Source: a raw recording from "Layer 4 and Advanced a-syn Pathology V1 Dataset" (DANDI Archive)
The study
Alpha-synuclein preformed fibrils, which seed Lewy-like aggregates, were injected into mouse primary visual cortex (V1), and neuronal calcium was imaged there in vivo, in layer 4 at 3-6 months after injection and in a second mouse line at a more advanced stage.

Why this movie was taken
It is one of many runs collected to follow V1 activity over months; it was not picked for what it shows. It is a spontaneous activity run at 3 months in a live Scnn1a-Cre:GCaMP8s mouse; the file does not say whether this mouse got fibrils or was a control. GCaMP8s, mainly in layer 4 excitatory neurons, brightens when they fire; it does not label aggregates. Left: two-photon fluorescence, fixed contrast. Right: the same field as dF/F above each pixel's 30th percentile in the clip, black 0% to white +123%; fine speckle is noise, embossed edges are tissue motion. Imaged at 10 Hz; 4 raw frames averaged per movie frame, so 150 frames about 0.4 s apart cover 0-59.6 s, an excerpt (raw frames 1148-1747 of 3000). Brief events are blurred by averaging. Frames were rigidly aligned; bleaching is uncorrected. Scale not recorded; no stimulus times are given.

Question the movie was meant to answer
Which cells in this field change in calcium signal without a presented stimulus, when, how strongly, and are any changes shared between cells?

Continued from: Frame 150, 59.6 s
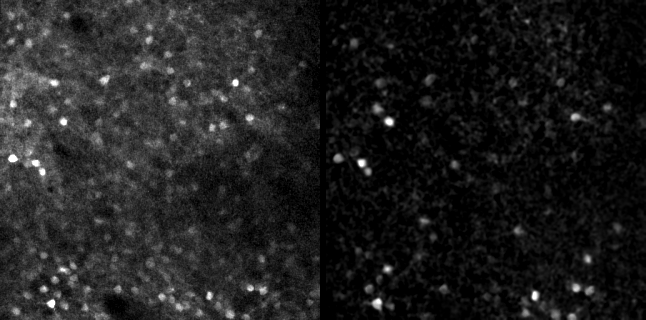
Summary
In this field of mouse V1, thalamic and recurrent input probably drive mainly layer 4 neurons, and GCaMP8s reports their spiking as somatic brightening. Only a minority of cells were strongly active at any time, in a changing set: of about 185 tracked, roughly 3-10 in the deep troughs and about 30 at the two largest crests. Neuropil, which pools local axons and dendrites, rose and fell over seconds. It was raised at 0 s, 14.4, 26.4, 33.6 and, most strongly, 54.8-55.2 s; the deep troughs came near 2.0, 17, 36.0 and 57.2 s, with shallower dips near 10, 21 and 38-39 s. Some neurons joined the rises, while others fired through the troughs. Bursts ranged from about a second to roughly 10 s, as in the lower-band neuron raised from about 22 to 33 s. Some cells recurred: a mid-field soma is active at 0 and 12.8 s, another at 31.6 and 53.6 s, and one lateral and two lower-band neurons burst together near 43 s and again near 55 s. By 59.6 s the strongest activity was in lateral and lower-band cells. Tissue motion clearly blurred somata at 16.4 s; in the troughs at 2, 36 and 57 s inactive somata kept most of their contrast, so loss of focus is not a sufficient explanation there.

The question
The movie answers much of it. Individual neurons in the upper field, mid-field and lower band clearly change without a presented stimulus. Compact flares at 12.8, 31.6, 53.6 and 59.6 s show which cells and roughly when, to 0.4 s. Strength is only relative: the strongest somata reach the top of the display range at +123%, and the baseline comes from the clip itself. Some changes are shared. After local neuropil was subtracted, the mean correlation between cells was small, about 0.04, but well above time-shifted controls, whose upper limit was about 0.005, and a few pairs were strongly linked, such as a mid-field soma and a lower-band neuron (0.82). Onsets and decays still differ, so the network is not firing as one. With no pupil, running or spike record, the source of the shared drive is unmeasured, and a minute of slow signals limits the statistics. Treatment is unknown, so no synuclein effect can be judged.

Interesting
1. Some neurons stay raised for many seconds, such as the lower-band cell present at 31.6 s, while others flare briefly. Repeated spiking is likely; slow calcium clearance is possible. I am confident of the duration, but not its cause. Faster imaging with targeted electrical recording would separate them.

2. One lateral and two lower-band neurons, the lateral one far from the others, burst together twice (pairwise correlations 0.75-0.78, and 0.42-0.50 after slow trends were removed). Recurring coactive ensembles are known from spontaneous activity in layer 2/3 of mouse visual cortex [PMC8376248]; whether this is one is a guess, since only two joint events are seen, the trio was picked afterwards, and one lower-band member also fired without the others at 34.8 s. Close neighbours are also slightly more correlated than distant cells, though signal bleed between them remains possible. The full 3000-frame run, then single-cell photostimulation, would test both.

3. One lateral-edge soma is bright in every raw frame, at or near the display maximum, yet often has little dF/F, then flares strongly at 54.8 s beside the recurring lateral neuron. It may carry high indicator content or raised resting calcium, but it can still burst. The brightness is certain; the cause is not. A z-stack to check nuclear filling, tracking over sessions and lifetime imaging with a calcium-calibrated indicator could distinguish these.

